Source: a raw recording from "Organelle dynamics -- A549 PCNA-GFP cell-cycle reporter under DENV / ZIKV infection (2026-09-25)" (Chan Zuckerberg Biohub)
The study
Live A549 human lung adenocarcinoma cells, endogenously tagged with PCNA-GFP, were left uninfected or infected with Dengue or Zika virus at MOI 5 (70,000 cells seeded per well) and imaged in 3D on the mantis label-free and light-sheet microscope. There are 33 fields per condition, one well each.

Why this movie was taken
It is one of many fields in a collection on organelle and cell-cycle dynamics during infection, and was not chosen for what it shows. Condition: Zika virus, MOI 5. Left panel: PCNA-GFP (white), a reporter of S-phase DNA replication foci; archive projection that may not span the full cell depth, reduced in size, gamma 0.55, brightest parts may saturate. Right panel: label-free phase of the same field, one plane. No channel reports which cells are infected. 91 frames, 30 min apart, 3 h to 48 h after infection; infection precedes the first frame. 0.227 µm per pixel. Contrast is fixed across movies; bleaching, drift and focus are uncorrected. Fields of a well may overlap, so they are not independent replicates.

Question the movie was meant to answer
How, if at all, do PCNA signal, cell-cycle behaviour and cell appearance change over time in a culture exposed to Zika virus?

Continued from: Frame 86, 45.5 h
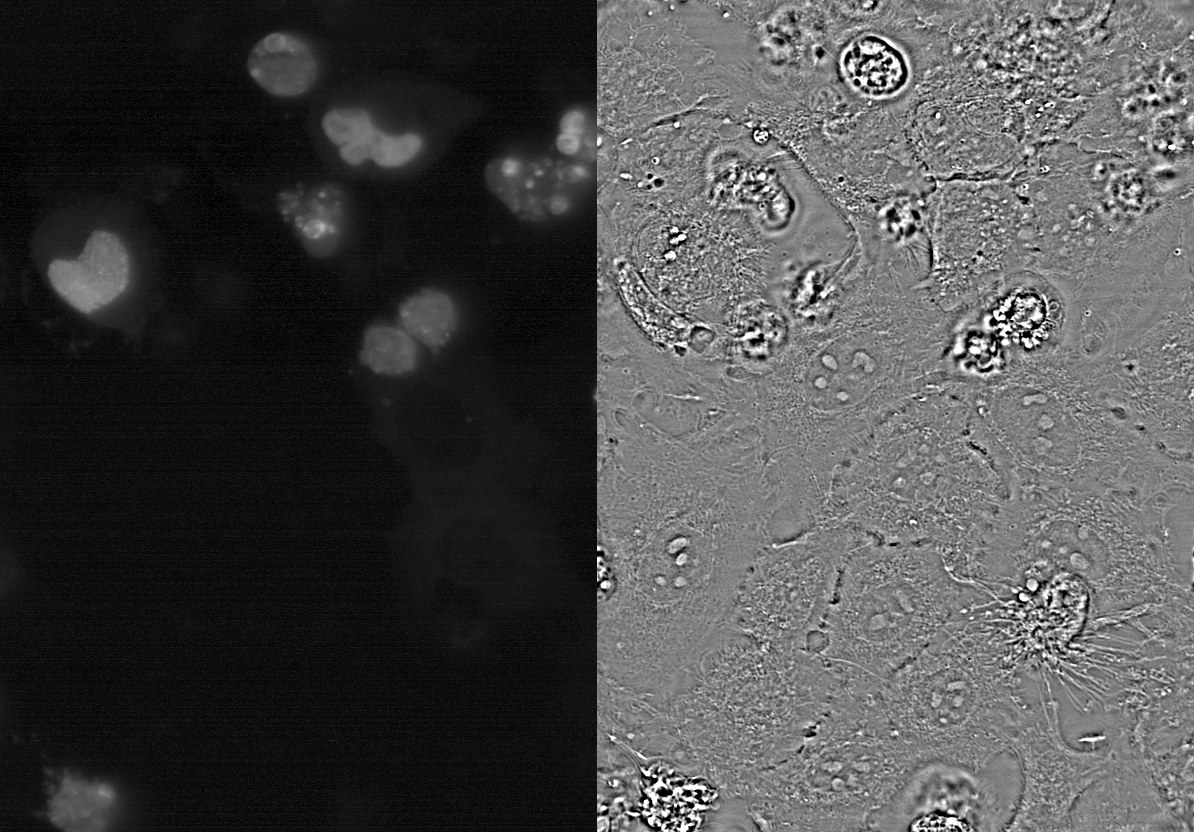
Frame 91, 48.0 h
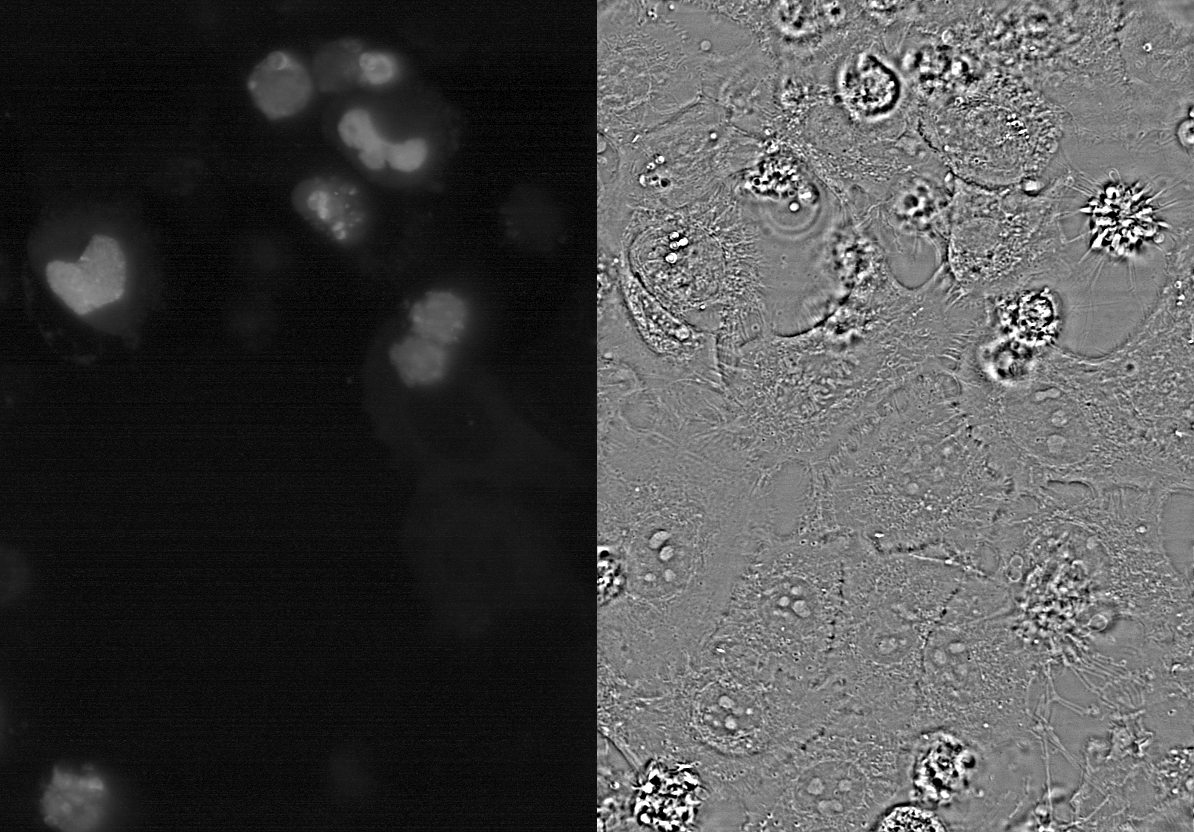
Cells keep contracting and detaching through the end of the movie. At the right edge, a very weakly tagged cell pulls in by 47.0 h, then shrinks to a dense body ringed with retraction fibres by 48.0 h, baring the substrate it had covered. Faint PCNA fills it, but no chromosomes or daughters show, so dying is likelier than mitosis. The PCNA-bright apoptotic bodies there vanish as it contracts; they probably rested on this cell and were dislodged, as engulfment should be slower.

The lower-sheet cell that stayed contracted at 45.5 h turns granular and blebbed, now favouring death, and a neighbour contracts sharply at 46.5 h, leaving thin tethers. The separated, dying pair still retains PCNA, so it has probably not lysed.

The surviving near-top daughter stays smooth, and the surviving 5 h sister remains diffuse and deeply indented, 30 h after losing its foci without dividing; no surviving tagged cell newly enters S phase or divides. Many untagged cells remain spread with clear nucleoli, so damage is patchy. Three uninfected fields of the experiment still showed S-phase entry or mitosis after 40 h and little death, so this late picture fits Zika toxicity, though infection of individual cells is unmeasured.

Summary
PCNA clamps polymerases to DNA, so it forms foci in S phase and is diffuse in G1 and G2. During mitosis it disperses when the nuclear envelope breaks down. Zika copies its RNA in the cytoplasm, so any effect on these nuclei would be indirect.

From 3 to 14.5 h the culture cycled: a nuclear pair, probably sisters, entered S phase together at 5 h, and other nuclei finished replication by 14 h. Tagged cells then divided between about 15 and 17 h and rebuilt importing nuclei within about 30 minutes. One sister, with a herniated nucleus, entered mitosis at 20.5 h and cleaved slowly by 23 h into two apposed daughters. The other lost its foci at 18 h, in a similar S phase of about 13 h, but never divided.

Death of tagged cells began at about 20.5 h in a daughter born at 15 h, took three nuclei that had recently lost most S-phase foci at 23, 30.5 and 32 h, then reached smooth-nucleated and untagged cells. An untagged cell still divided at 40 h. By 48 h several cells had detached or fragmented, yet many remained spread.

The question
This movie answers the question partly. PCNA moved through normal S, G2 and mitotic patterns early (5, 14 and 15.5-17.5 h). Later, tagged cells stopped entering S phase or dividing: one nucleus stayed diffuse for 30 h after losing its foci, and two near-top daughters stayed smooth from 17.5 h until one died at 43.5 h. Appearance shifted from a spread sheet (14.5 h) to scattered dying cells (30.5 h), then patchy loss (48 h). In three uninfected fields of the same experiment, cells kept replicating and dividing past 40 h with few deaths, and PCNA signal rose while here it fell by about half, so bleaching is not a sufficient explanation. Two other fields of the Zika well also filled with dying cells. An effect of Zika exposure is therefore likely, but each condition is one well, tagged cells are few and no marker shows which cells were infected.

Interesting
1. Three nuclei, one of the 5 h sisters and the right-edge pair, went from fine foci to diffuse PCNA without the bright coarse foci seen before G2 elsewhere, and none divided. Two died; one remained for 30 h. Replication may have stopped early, or finished before a G2-like arrest. The pattern is fairly certain, its cause unknown. Combine tracking with EdU pulses, DNA content, γH2AX and viral-antigen staining.

2. Granular, PCNA-poor zones of up to about 100 µm² formed beside the nucleus in the edge daughter (15.5-20 h) and in the damaged sister's two daughters (from about 24 h). Nucleoli lay outside them, so they are not nuclei. Zika concentrates ER into perinuclear compartments of 50-300 µm² in other cells (PMC10754076), so these may report infection without a label. The zones are clear, their viral identity a guess. Stain dsRNA, NS3 and ER, and score uninfected daughters.

3. Nuclei became bent, lobed or herniated, some before death. The edge daughter's nucleus bent directly around its PCNA-poor zone, which suggests that such compartments push on nuclei, but the 5 h herniation came early and lobed nuclei also occur in uninfected fields. Measure nuclear shape against viral dsRNA and lamin staining, with uninfected controls.

